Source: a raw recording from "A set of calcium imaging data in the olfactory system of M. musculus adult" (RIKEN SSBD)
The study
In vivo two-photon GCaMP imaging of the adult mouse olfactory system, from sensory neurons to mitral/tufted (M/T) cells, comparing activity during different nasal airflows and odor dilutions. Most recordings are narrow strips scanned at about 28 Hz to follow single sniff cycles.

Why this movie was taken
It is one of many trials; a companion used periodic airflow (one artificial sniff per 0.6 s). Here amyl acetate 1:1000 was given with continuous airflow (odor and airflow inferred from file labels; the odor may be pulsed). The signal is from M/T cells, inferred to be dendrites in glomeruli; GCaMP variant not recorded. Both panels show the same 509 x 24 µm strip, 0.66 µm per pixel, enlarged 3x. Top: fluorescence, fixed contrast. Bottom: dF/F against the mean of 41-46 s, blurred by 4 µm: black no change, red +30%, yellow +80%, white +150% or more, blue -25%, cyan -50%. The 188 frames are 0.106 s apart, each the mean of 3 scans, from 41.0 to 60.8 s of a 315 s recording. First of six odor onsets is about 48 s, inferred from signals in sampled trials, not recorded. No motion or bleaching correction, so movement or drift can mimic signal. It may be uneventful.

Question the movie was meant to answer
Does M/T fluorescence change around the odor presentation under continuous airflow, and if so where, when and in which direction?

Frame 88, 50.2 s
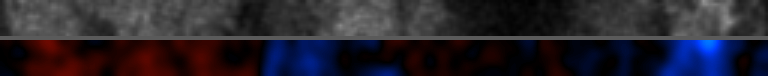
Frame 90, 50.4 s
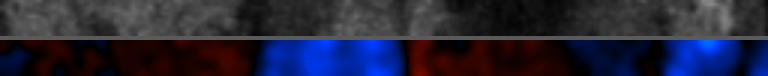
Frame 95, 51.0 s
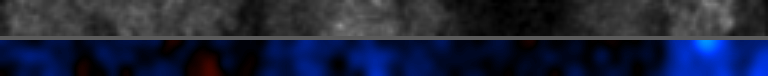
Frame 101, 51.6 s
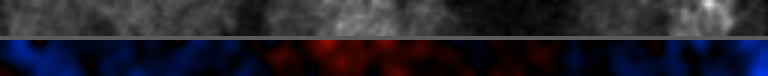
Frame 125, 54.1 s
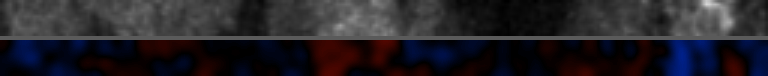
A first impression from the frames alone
M/T tufts hold a pattern of opposite signs for about two seconds, then several release together near 53.5-53.9 s, possibly a hidden odor offset. Seen: from about 51.3-51.6 s to 53.4 s the M/T dendrites of the middle glomerulus stay about 3-13% above rest, while the opposite end glomerulus, the brightest tuft and the cut-end patch are below rest. By 53.9 s the middle plateau has shrunk and the end glomerulus and most of the brightest tuft are close to rest. The notes treated this as rebound and recovery. Inference: the two bursts may be the onset phase, this pattern the sustained odor response (one glomerulus excited, others suppressed), and the joint release the end of odor, roughly 5 s after the 48.7 s onset. Lateral inhibition between glomeruli is known from other work and could produce the opposite signs. The amplitudes are small, the cut-end patch climbs more gradually, and a slow depth change is not excluded.

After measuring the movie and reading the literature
Smell-activated cell cluster glows again after its burst
After a brief strong odor response, one cluster of olfactory bulb output-cell dendrites dips and then glows weakly again for two seconds or more while other responding clusters stay dim, in both recordings checked; a joint end of this pattern at 53.5 s is not shown, and whether the odor was still present could not be tested directly.

What could not be tested comes first: there is no odor valve log, no calcium-insensitive channel, and only one presentation in each of two movies. The odor's end and any mechanism are therefore inferences.

The first reader saw glomeruli holding opposite signs for about two seconds, then letting go together near 53.5 s, perhaps at a hidden odor offset. The first part is real. The second is mostly one glomerulus.

Every measured responding region bursts from about 48.8 s and ends by 49.9 s. The middle glomerulus then undershoots and rises again, to about +4 to +10% in the movie's own dF/F, while end glomerulus, brightest tuft and cut-end patch sit 7 to 12% below rest. All 8 of 8 columns across the middle glomerulus show the late rise in both movies; 0 of 9 columns in the end glomerulus, right glomerulus and tuft do. Borders match those of the burst and the field moves by less than 0.1 um, so drift is unlikely. The middle then drops within half a second, beyond any comparison time.

The others do not clearly join. A non-responding glomerulus brightens equally at 53.5 s; with it subtracted, 0 of 4 regions step up then. Some evidence goes the other way: the cut end rises at 52.9-53.4 s in both movies, and the middle begins to fall at about 53.3-53.4 s in both. In the companion, however, the fall is gradual, half gone at 54.7 s, and end glomerulus and tuft do not step at 53.5 s.

The companion's artificial sniff every 0.6 s gives an independent test. At rest it modulates the middle glomerulus by 20-24%; during the late rise only by 4-7%. In 3 of 3 non-responding regions the sniff modulation is cut only between 48.85 and 50.05 s and then returns. Odor-driven suppression of neighbours thus appears to end with the bursts. Caution is needed: modulation was already lost in the trough, and partly in regions with no late rise, so adapted receptors under a longer odor remain possible.

My reading, at about 0.65, is an after-response following effective odor input that ended near 50 s: tonic re-excitation of the strongly driven middle glomerulus while other responders recover from undershoot. A true offset near 53.4 s keeps about 0.22.

Averaging of three scans cannot hide a rhythm that the same frames show elsewhere, and display offset changes amplitudes, not signs.

The nearest opened paper (PMC13066794) already reports opposed post-odor M/T patterns. What is left is re-excitation of a strong ON glomerulus with weak sniff-locking, in one field of view: a lead. Two closer-sounding papers on persistent activity could not be read.

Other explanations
1. Sustained odor response with odor offset near 53.3-53.5 s (first reader). For: abrupt middle drop in the main movie; the fall reaches 80% of peak at 53.39 and 53.28 s in the two movies; cut end rises near 53.2-53.4 s in both raw traces; a 5-s odor is used elsewhere (PMC13066794). Against: companion decline gradual; 0 of 4 other regions step at 53.5 s beyond the non-responder; neighbour suppression ends near 50 s in 3 of 3; late rise hardly sniff-modulated. About 0.22, higher than in my first draft because of the timing agreement found in a check.
2. Lateral inhibition by the middle glomerulus holds the others down during the late rise. For: opposite signs. Against: tuft and cut end are deepest at 50.3-51.5 s, when the middle is in or just leaving its trough; no upward step at 53.5 s once the shared signal is removed; the larger late rise in the companion does not deepen the end glomerulus. About 0.06 as main cause.
3. Focus or motion. Against: shift no more than 0.09 um; sharp glomerular borders; flat neighbours; repeats. About 0.03.
4. Bleaching or slow baseline drift. At most part of the decline after 54 s. About 0.02.
5. Blood-flow, light or neuropil fluctuation shared by regions. Can explain the step shared with the non-responder at 53.5 s, not the opposite signs. Minor contributor, about 0.02 as main cause.
6. Projection or display. Averaging 3 scans (0.106 s) cannot remove a 0.6-s rhythm: the same frames show it at rest and in neighbours. The display black level inflates dF/F but cannot invert signs. The excerpt hides presentations 2-6, so chance timing of the step in a single trial is possible.

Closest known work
Nearest opened: PMC13066794 (passages read): mouse M/T glomerular dendrites, Thy1-GCaMP6f, 5-s odors; ON and OFF patterns anticorrelated, ON responders suppressed after odor, other glomeruli excited, for seconds. Same: undershoot in responders, opposed glomerular signs, same kind of signal. Left as new: a strong ON glomerulus excited a second time after its own trough, with reduced sniff-locking.
Patterson, Lagier and Carleton 2013 (PMC3761593, tried, not in the open collection): post-odor 'afterimage' by title. Matsumoto et al. 2009 (seen in the reference list of PMC8059884, not opened): odor-induced persistent discharge of mitral cells, by title. Both are leads that could make this already known.
PMC8059884 (passages read): diverse glutamate input to M/T cells, including prolonged signals returning slowly after odor; MT suppression nearly always accompanied by glutamate suppression.
PMC4219419 (passages read): mitral cells occasionally show off-responses, tufted cells none.
PMC6597857 (passages read): multiphasic inhalation-linked M/T responses.
PMC4585128 (passages read): habituation after 30-s odor attributed to the periphery; supports adaptation as a cause of lost sniff-locking.
PMC7378796 (passages read): sniff-locking visible in GCaMP6f signals.

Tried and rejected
Step statistics in both movies, raw and with the non-responder subtracted: no joint step at 53.5 s. My first draft said that tuft and cut end do not step in the companion; the added test shows the cut end stepping +14.8% at 53.39 s and the tuft +9.1% at 55.19 s (null 95th 7.8, maximum 11.0), so that statement was withdrawn for the cut end. Changepoint fits in the companion mostly favour a step over a line, including middle and cut end, so they do not separate steps from curved recovery. Exponential recovery fits: residuals up to 6% near 53 s, about the fit rms; not decisive. First registration script failed on an argument, replaced by correlation shifts. Sniff-frequency fit in the main movie: about 4% or less in glomeruli at rest, as expected with no rhythm. Burst-window sniff amplitudes in the middle glomerulus are imprecise (SE about 16%). Nine searches returned results; the tenth found none left.

